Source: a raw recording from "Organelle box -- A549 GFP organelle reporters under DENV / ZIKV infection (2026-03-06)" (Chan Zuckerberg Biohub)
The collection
Live A549 human lung adenocarcinoma cells, each well carrying one GFP-tagged organelle marker, were imaged in 3D every 6 h under Dengue infection, Zika infection or no infection (two control wells). For the PEX3 marker there are 8 Zika fields (well D6), 9 Dengue fields (C6) and 17 uninfected fields (A6, B6). Fields of one well may overlap and are not independent replicates.

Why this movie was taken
It is one Zika-well field (D6) of that survey, not chosen for what it shows, so it may be uneventful. Left: GFP-tagged PEX3, a peroxisome marker, as a maximum projection that may not span the whole cell depth; gamma 0.7, and the brightest parts can saturate. Right: label-free phase of the same field, one plane, reconstructed from brightfield. Spinning-disk confocal, 0.353 µm per pixel. Four frames at 0, 6, 12 and 18 h after the first; filming began a few hours after virus was added, exact delay and dose not given. No channel shows which cells are infected. Cells can move, divide or detach unseen between frames. Bleaching, drift and focus are uncorrected.

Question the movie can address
Do the amount, brightness or arrangement of the PEX3 signal, and the shape or number of cells, change over 18 h in the Zika well, and does any change differ from that in uninfected fields?

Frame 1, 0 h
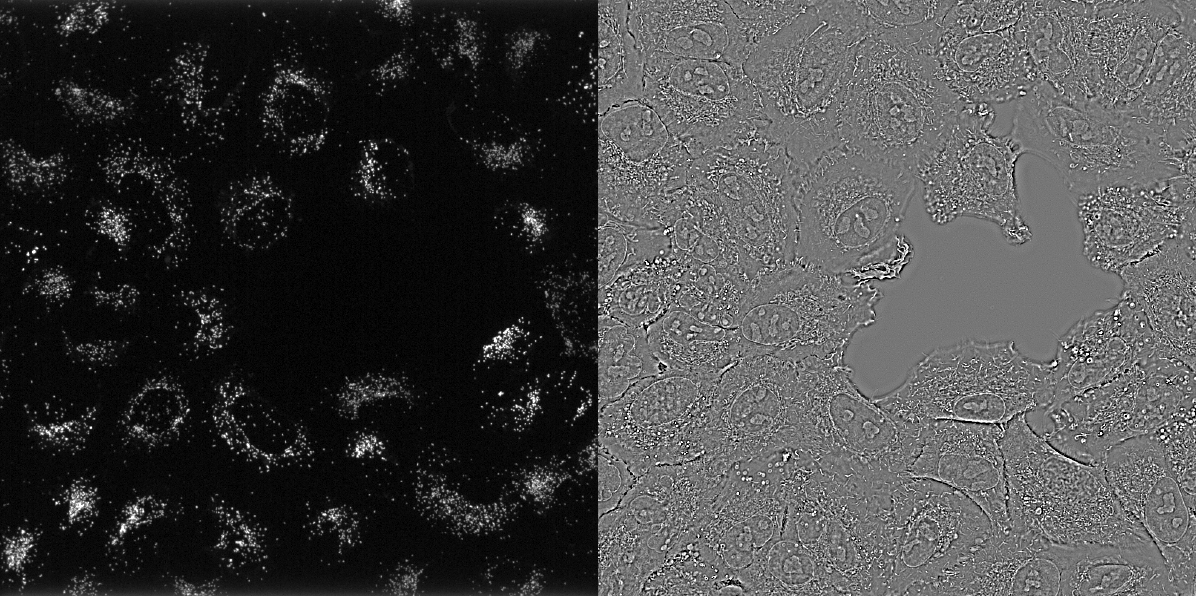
These A549 lung epithelial cells carry GFP on PEX3, the peroxisomal membrane protein that docks PEX19 so that newly made membrane proteins can be inserted. Each punctum is therefore probably one peroxisome or a tight group. Peroxisomes shorten very-long-chain fatty acids, make ether-lipid precursors and break down hydrogen peroxide. They also carry some of the antiviral adaptor MAVS. In other cells Zika capsid binds PEX19 and infection lowers PEX3 and peroxisome number, by 24 to 48 h in astrocytes (PMC6678468), although the capsid may block peroxisome formation without needing PEX19 (PMC8874546). The experiment asks whether Zika changes this population over 18 h.

At this first time point, a few hours after virus was added, the peroxisome population looks intact. Most cells hold many separate puncta with little diffuse GFP between them, as expected if PEX3 is mostly in peroxisomal membranes. In some cells they ring the nucleus; in others they crowd to one side, probably held near the microtubule-organising centre by dynein transport. A few cells, mainly beside the gap, carry larger, brighter puncta, a difference that could reflect expression or peroxisome size; infection cannot be read from it. In many cells fine, thread-like organelles, probably mitochondria, fan out from the nucleus. The cells form a nearly closed, flat sheet around one bare gap of about 3,500 µm² that they could spread into. One shrunken, crumpled cell or remnant lies on its margin, but overt cell damage is otherwise not evident.

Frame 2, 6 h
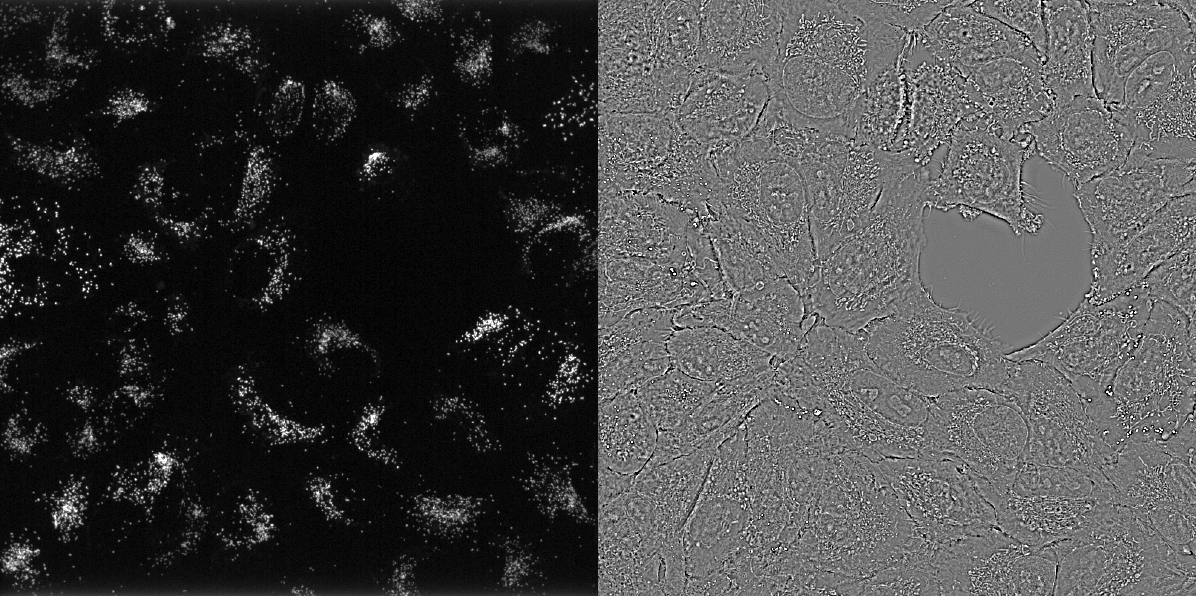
The epithelial sheet is closing its gap, and the peroxisome population persists. Cells along the left and lower margins have spread or crawled into the bare area, leaving a smaller, rounder hole of about 1,900 µm², roughly half its earlier size. Its smooth, curved edges suggest tension along the margin, perhaps from an actomyosin cable, while fine spikes on some edge cells could be filopodia or retraction fibres. The crumpled cell or remnant is gone, having detached or been displaced.

Near the top, two small cells with similar PEX3 patterns lie side by side where one peroxisome-ringed cell lay before. They are probably daughters that shared its peroxisomes, though mitosis itself fell between frames.

Peroxisomes remain discrete, without a rise in diffuse GFP. In the cell projecting into the gap they have gathered from a loose arc beside the nucleus into a tighter cluster, probably through microtubule transport, and coarse round granules now crowd around its nucleus. Cells with sparse, bright puncta now fill part of the left edge, where only a few such puncta showed before, so they probably crawled in. Nothing here indicates field-wide peroxisome loss or widespread cell death, but infection of individual cells remains unknown.

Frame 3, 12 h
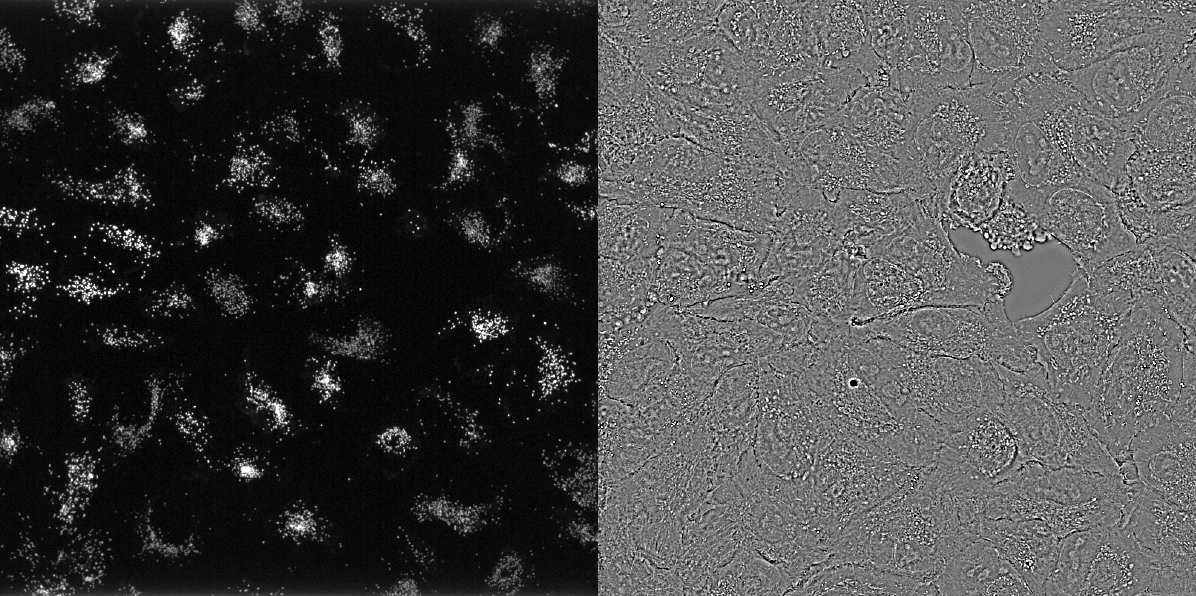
The sheet keeps closing its gap, now a narrow opening of about 300 µm², but one cell at its rim appears to be dying or already dead. At the upper margin, where a cell projected into the gap at 6 h, a contracted, coarsely granular cell keeps a normal-looking peroxisome cluster, while the blebbed mass beside it holds only about five bright puncta. That mass is probably a failing cell or remnant that has lost most of its PEX3 signal. A lumpy protrusion from the left margin could instead be ruffling during migration. Below the gap, another contracted, granular cell has drawn its peroxisomes into a small ring. Preparation for division or early injury could cause such contraction, and Zika cannot be assigned.

Elsewhere peroxisomes persist as discrete puncta without a rise in diffuse GFP, and in more cells they are packed compactly. Beside the gap, a cell whose large peroxisomes trailed away on one side now holds most in one cluster. Inward transport is likely, though crowding and a smaller cell footprint would also concentrate them. The group with large, bright puncta at the left edge has reached further in, perhaps after division. Some cells near the gap hold coarse round granules beside the nucleus where fine threads were usual at 0 h, perhaps fragmented mitochondria, but this is not yet field-wide.

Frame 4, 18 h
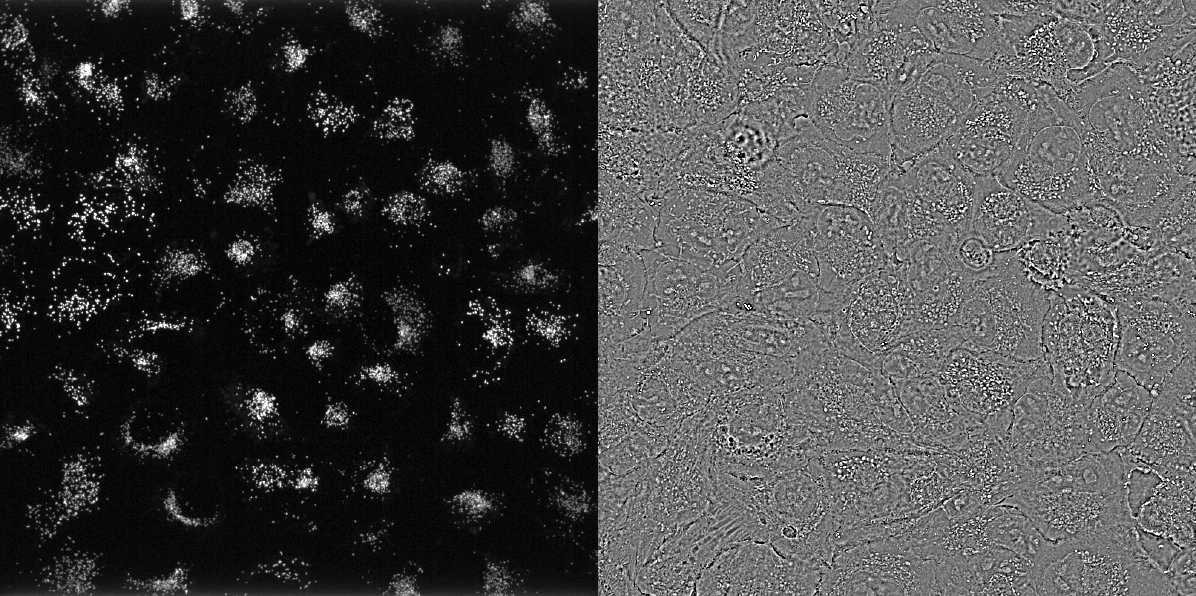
The sheet has closed the large gap, and the cells' interiors have changed: in many, coarse round granules now pack around the nucleus, where fine threads were usual at 0 h. Dense bright granules are about 40% more frequent per cell area than at 12 h. They may be fragmented, swollen mitochondria, with vesicles or lipid droplets mixed in. In other cells Zika fragments mitochondria (PMC7785723) and gathers ER beside the nucleus as replication compartments (PMC10754076), but crowding, stress and focus could also contribute.

The peroxisome-poor, blebbed mass, or a similar one, remains at the former opening. A rounded, bubbly body with no matching peroxisome cluster lies over the sheet at upper left. Both suggest scattered cell death or detachment. Just below the former gap, a cell with a sharp, scalloped border has its large peroxisomes in a somewhat looser arrangement; if it is the cell that clustered them at 12 h, clustering can partly relax.

Across the field most peroxisome clusters are more compact, often within the granular zone beside the nucleus, while the large-punctum cells at left keep theirs dispersed. Two lower-left cells hold theirs in crescents around the nucleus, one along a row of vacuole-like bodies, but curved arrays were present earlier. PEX3 signal has not fallen: discrete puncta persist and look brighter, without diffuse GFP.

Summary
A549 peroxisomes carry GFP-PEX3 in their membranes. Motors and anchoring along microtubules probably set their position, while growth, fission and inheritance at division maintain their number. At 0 h, many cells spread discrete peroxisomes around or beside the nucleus, and the sheet surrounded a bare gap of about 3,500 µm². By 6 h edge cells had halved the gap, and one peroxisome-ringed cell had apparently been replaced by two daughters. By 12 h about 300 µm² remained, with a contracted cell and a blebbed, peroxisome-poor mass at its rim. By 18 h the gap had closed. The field then held more, smaller peroxisome groups (roughly 46 at 0 h, 56 at 18 h), consistent with division and crowding, although cells also crossed the field edge. The clearest late change was in the cytoplasm: fine threads, probably mitochondria, gave way in many cells to coarse round granules beside the nucleus. A few blebbed or rounded bodies suggested scattered death or detachment.

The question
Partly. PEX3 was not lost: its displayed signal per cell-covered area rose by about a quarter, resolved puncta per area stayed nearly constant, and diffuse GFP did not rise. Another Zika field rose 14% but resolved fewer puncta as they clustered; four uninfected fields ranged from a 5% fall to a 19% rise, so the brightness difference is weak. Peroxisome groups tightened (half of the signal within 4.6 µm of the group centre at 0 h, 4.0 µm at 18 h; 5.2 to 3.7 µm in the other Zika field). One uninfected field tightened as much and another partly, while two did not, so this is not specific. Peroxisome-group counts rose under both conditions. Phase texture did differ: round granules per cell area rose by 34% here and 75% in the other Zika field, but fell in all four uninfected fields, where cells examined closely at 18 h kept finer, thread-like organelles. This fits an effect of infection but does not prove one. Both Zika fields come from one well, infected cells are unmarked, focus is uncontrolled, and the Zika sheets were denser from the start (gap 8% or less of the field, against 28 to 36% in the uninfected fields). Early loss of peroxisomes to Zika is not seen; in astrocytes PEX protein loss was evident at 24 h and stronger at 48 h (PMC6678468), so filming may have ended too soon.

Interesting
1. Round granules replace fine threads in many cells by 18 h, and peroxisomes often sit within the same zone beside the nucleus. Mitochondrial fragmentation, vesicle build-up or a replication compartment crowding organelles are possible. The texture change is fairly certain; its identity and viral cause are not. Staining for TOM20, double-stranded RNA, Zika NS3 and lipid droplets, with density-matched uninfected cells, would separate these.

2. Cells with unusually large, bright puncta are present beside the gap from 0 h and at the left from 6 h. They may have impaired peroxisome fission, high PEX3 expression or peroxisome clumping. Their early presence argues against a late viral effect; their cause and kinship are unknown. Frequent imaging would test descent, and PMP70, catalase and DRP1 staining with super-resolution would test the cause.

3. The blebbed mass at the gap holds only a few PEX3 puncta at 12 h, while the contracted cell touching it keeps a full cluster. Dying cells may lose or dilute peroxisomes late, or the mass may be a fragment that never held many. Moderate confidence, as it may lie partly outside the imaged depth. Live imaging every few minutes with a membrane-permeability dye and a caspase reporter would show the order of events.

